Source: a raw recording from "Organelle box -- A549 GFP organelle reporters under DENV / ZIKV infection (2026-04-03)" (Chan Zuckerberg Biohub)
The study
Live A549 human lung adenocarcinoma cells, each well carrying one of six GFP-tagged organelle markers, were imaged in 3D every 6 h on a spinning-disk confocal, either uninfected (two wells), with dengue virus or with Zika virus. The collection allows organelle reporters to be compared across these conditions; no single field was chosen for what it shows.

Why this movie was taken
It is one of nine Zika-well fields (well D6) with this marker. Left: GFP-tagged MAP1LC3B, a marker for autophagosomes, as a maximum projection that may not span the whole cell depth, shown with gamma 0.7; the brightest parts can saturate. Right: label-free phase, one plane, reconstructed from brightfield. Scale 0.352 µm per pixel. Only 4 frames, at 0, 6, 12 and 18 h after the first frame; filming began a few hours after virus was added, exact delay and dose not given. No channel reports which cells are infected. Cells can move, divide or detach unseen between frames. Contrast is fixed; bleaching, drift and focus are uncorrected. Fields of one well may overlap and are not independent replicates.

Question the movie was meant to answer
In a well given Zika virus, do the distribution and brightness of GFP-MAP1LC3B, and the shape, number and arrangement of the cells, change or stay the same over 18 h?

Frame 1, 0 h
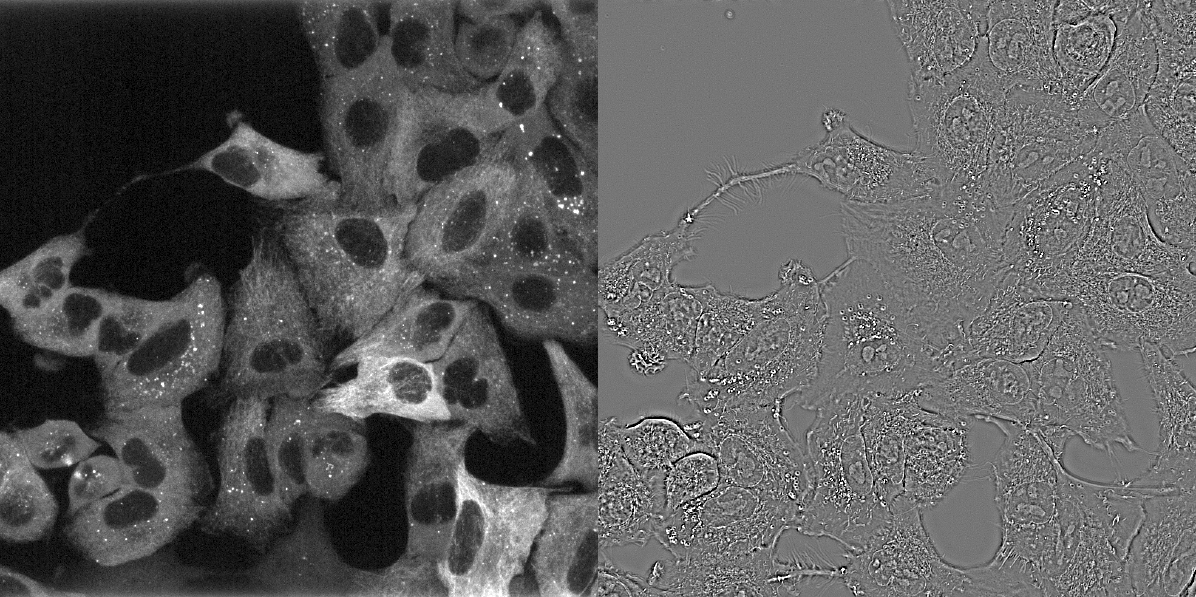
These A549 lung epithelial cells carry GFP-MAP1LC3B, which reports two pools of one protein. Unlipidated LC3 is spread through the cytosol. When autophagy is engaged, LC3 is coupled to phosphatidylethanolamine on forming autophagosomes and appears as puncta, until fusion with lysosomes degrades or quenches it. Puncta number therefore reflects both formation and clearance, and cannot by itself give flux.

Zika replicates on remodelled ER. In other cells its NS4A and NS4B proteins induce autophagy by suppressing Akt-mTOR, while its protease cleaves the ER-phagy receptor FAM134B. The movie asks whether LC3 or the cell sheet changes as infection could progress. Virus was added hours ago, so this is not a pre-infection baseline, and infected cells cannot be identified.

Now most LC3 is diffuse and cytoplasmic, with nuclei comparatively dark. Many cells hold a few small puncta, probably basal autophagy, while some contain larger clusters. Reporter level varies severalfold, probably from unequal expression. The brightest cells look fibrous, perhaps because LC3 associates with microtubules. Several nuclei are lobed, which could precede infection. The cells form a spread but incomplete sheet; one at the open edge stays joined to a neighbouring group by a long process bearing fine, filopodia-like or retraction fibres. A few cells are rounder, without evident widespread death.

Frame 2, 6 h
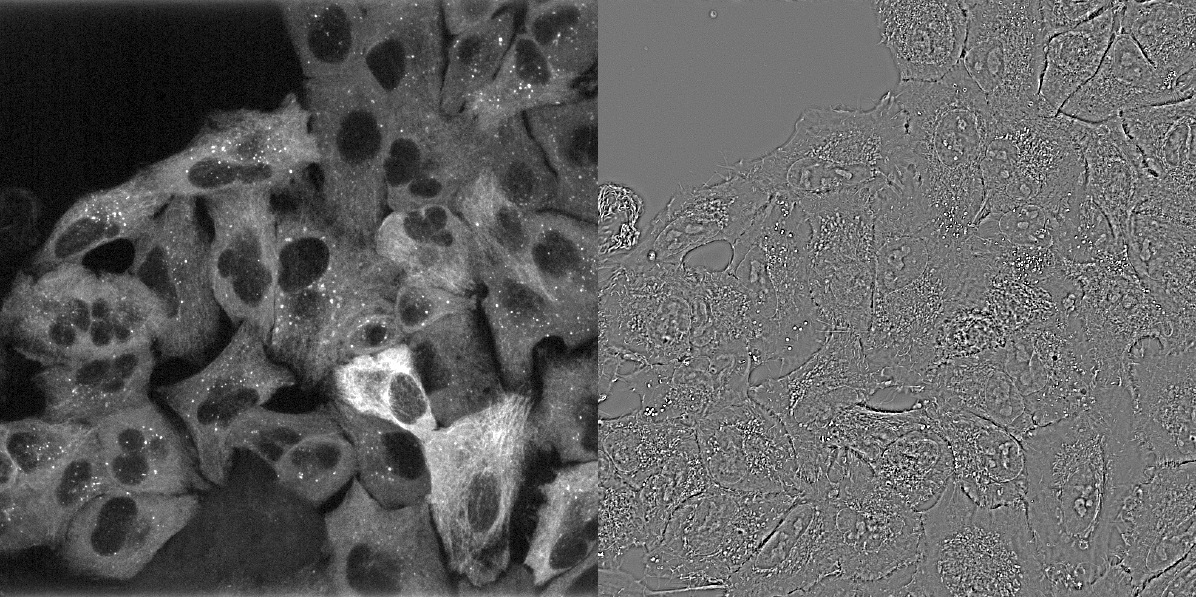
The cells spread and moved together, closing most of the gaps in the sheet: they covered about 73% of the field at 0 h and cover about 85% now. Cells fill the space beneath the long bridging process, leaving one small hole of roughly 100 µm², and the lower gaps have closed too, one of them around a broad cell with very little LC3. This is ordinary behaviour for motile epithelial cells meeting open substrate, so Zika need not be driving it; division or arrival from outside the field could also contribute. Two small, thick cells now lie side by side in the middle of the sheet, coarse-textured in phase; they could be recent daughters or cells that moved in.

LC3 remains mostly cytosolic. Bright puncta are no denser over the field as a whole, about 34 per 10,000 µm² against 35 before, but they have become more conspicuous beside the nuclei of two cells at the free margin, where autophagosomes commonly meet lysosomes. More formation or slower clearance in those cells could explain this, as could cell replacement or focus. The brightest cells stay bright and fibrous, which fits unequal reporter expression better than a new autophagic response.

More nuclei now look lobed than at 0 h. Near the margin, a cluster of LC3-poor lobes probably belongs to two abutting cells or nuclei, because phase shows a straight border between them. In some cells phase shows a smoother nuclear outline than LC3 suggests, so LC3-rich cytoplasm over or against the nucleus may exaggerate the lobes. A textured, weakly LC3-positive lobe at the field edge resembles the ruffles seen on other cells at 0 h, so it is more likely a protruding cell edge than a dying cell.

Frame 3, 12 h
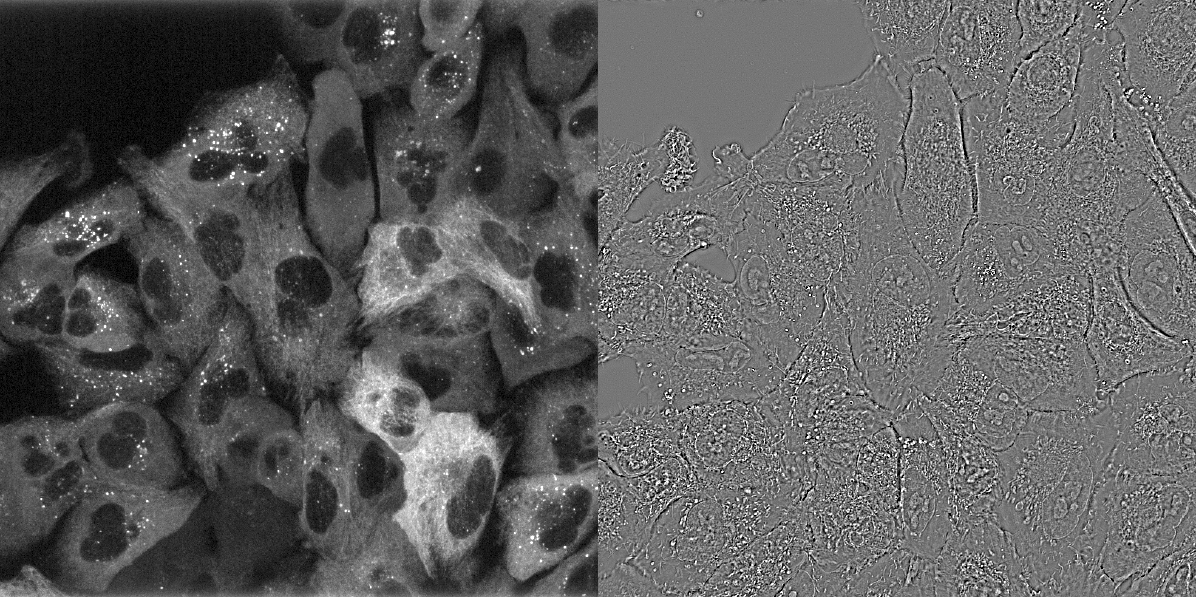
More LC3 is now held in membrane structures in a subset of cells. Two cells at the free margin and a few deeper in the sheet carry larger, brighter puncta clustered beside their nuclei. Within 30 µm of the margin bright puncta have risen from about 44 to 110 per 10,000 µm², while farther in they changed little, from about 32 to 40. This strengthens the 6 h impression and makes a focus effect a less likely sole explanation, because neighbours, including an elongated cell near the margin, remain almost entirely diffuse. Autophagosomes may be forming faster or clearing more slowly. Uneven infection could produce such a mosaic, but so could starvation, stress or differing reporter levels.

The richest margin cell also has a nucleus pinched nearly in two, pressed against a round LC3-poor zone that phase shows as finely granular, ringed by granules and without nucleoli, so probably cytoplasmic. In another cell LC3-rich strands cross and groove the nucleus. In Zika-infected A549 cells replication vesicles gather on one side of the nucleus [PMC13288479], and microtubules can form a cage around Zika factories [PMC11891074]; either could press on nuclei, but nothing here reports virus, and lobing was present from the start.

The lower of the two long-standing bright cells has become more compact and brighter, and its fibres stand out less, probably because a thicker cell overlays more cytosolic LC3 on them. Two adjoining cells above them now show bright, fibrous LC3, so the fading is not a loss of focus across the field.

The sheet is still rearranging rather than steadily closing: the small hole persists, a gap nearby at the field edge has widened and the margin is more ragged. Most cells remain spread, without widespread death.

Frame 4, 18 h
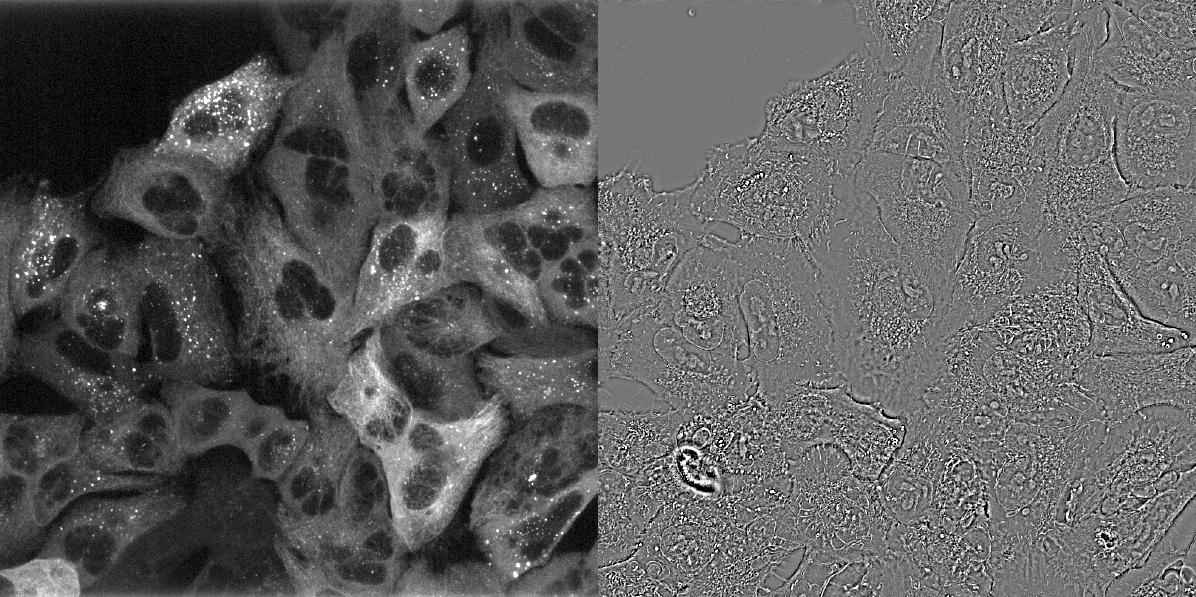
LC3-marked membranes keep building up in some cells, but modestly and unevenly. Near the margin bright puncta rise further, from about 110 to 142 per 10,000 µm²; farther in they are essentially level, near 42, and the upper sheet has no fewer than at 12 h, although its most compact clusters look more dispersed. One margin cell is now packed with puncta, while the cell next to it along the edge stays nearly diffuse, so being at the edge is not enough to cause this. Of the two adjoining bright, fibrous cells, now separated by a clear boundary, one carries a new cluster of puncta beside its nucleus and is a little dimmer in places. LC3 recruitment followed by lysosomal turnover could do this, as could spreading or bleaching.

The lower bright cell has spread into a triangle and its fibres stand out again as clearly as at 6 h, so their fading at 12 h was reversible and probably tied to cell shape.

Nuclear lobing remains common, with little overall increase since 12 h, though some cells are strikingly multilobed; in the far-side cells phase traces separate lobes or nuclei, so these are not just LC3 shadows. The lower bright cell has gained a round LC3-poor compartment, perhaps a nuclear lobe, micronucleus or vacuole; its bright neighbour already had a small one at 12 h. Cytoplasmic remodelling by Zika could contribute, but so could faulty division.

What appears to be the same small hole has shrunk but is still open, and the sheet covers about the same area as at 12 h. A highly refractile body over the lower sheet has no matching LC3 signal, so it may be debris or a cell remnant; most cells stay spread. None of this can be assigned to Zika from this field alone.

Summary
A549 cells keep most GFP-MAP1LC3B in the cytosol. Autophagy couples LC3 to membranes, where it appears as puncta until lysosomes degrade or quench it, so puncta report the balance of formation and clearance rather than flux. At 0 h LC3 was mostly diffuse, with small puncta in many cells and larger clusters in a few. By 6 h cells had spread and rearranged to fill most of the large gap, raising cover from about 73% to 85%; puncta were no denser overall but stood out more in two margin cells. At 12 h large clusters marked margin cells and a few deeper ones, while neighbours stayed diffuse. At 18 h some margin cells were densely punctate, one beside them was not, and puncta deeper in the sheet had hardly changed. Very bright cells persisted throughout, probably from unequal reporter expression. Nuclear lobing, present at 0 h, became more common by 6 h and stayed so. The sheet kept remodelling without widespread death; no dying cell could be identified with confidence.

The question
Partly answered. LC3 distribution changed: bright puncta went from about 35 to 54 per 10,000 µm², almost all after 6 h and mostly within 30 µm of the free margin, where they rose from about 24 to 142. Median cell brightness fell by about a sixth, but by a similar amount in one uninfected field, so bleaching or spreading may account for it; gamma and saturation also limit comparison. Cells spread mostly between 0 and 6 h, and more nuclei looked lobed later. Cell number cannot be followed reliably because cells may divide, leave or enter unseen. The puncta rise cannot be attributed to Zika: infected cells are unmarked and there is no pre-infection frame. In three uninfected fields viewed for comparison, one more than doubled its puncta (about 19 to 46 per 10,000 µm²), one rose from a low level and one fell, while two other fields of this Zika well rose slightly or nearly doubled. Lobed nuclei also occur in the uninfected fields.

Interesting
First, several nuclei are deeply multilobed or multiple, strikingly in cells at the sheet's far side at 18 h, and one margin nucleus is pinched against a round LC3-poor zone without nucleoli. In Zika-infected A549 cells replication vesicles cluster on one side of the nucleus [PMC13288479], so such a zone could be viral; a Golgi region, an aggresome, failed division or A549 heterogeneity are alternatives. The shape is clear, the cause is not. Staining DNA, lamin and viral NS3 or envelope in infected and uninfected wells would separate these.

Second, the richest puncta at 12 and 18 h lie in free-margin cells, but not in all of them. Stress or local infection might raise formation or slow clearance. I am confident of the pattern in this field; other fields show it weakly or not at all, and in one uninfected field the richest cells lay inside a group. Measuring puncta against edge distance and infection, with and without bafilomycin A1, would test it.

Third, fibrous LC3 in one bright cell faded at 12 h as the cell became compact and returned at 18 h as it spread. LC3 is a microtubule-binding protein [PMC2843706], so it may follow microtubules that are easier to see in a thin cell, or overexpression may exaggerate this. I am fairly sure of the reversal but not the filament identity; a tubulin label and nocodazole would test it.

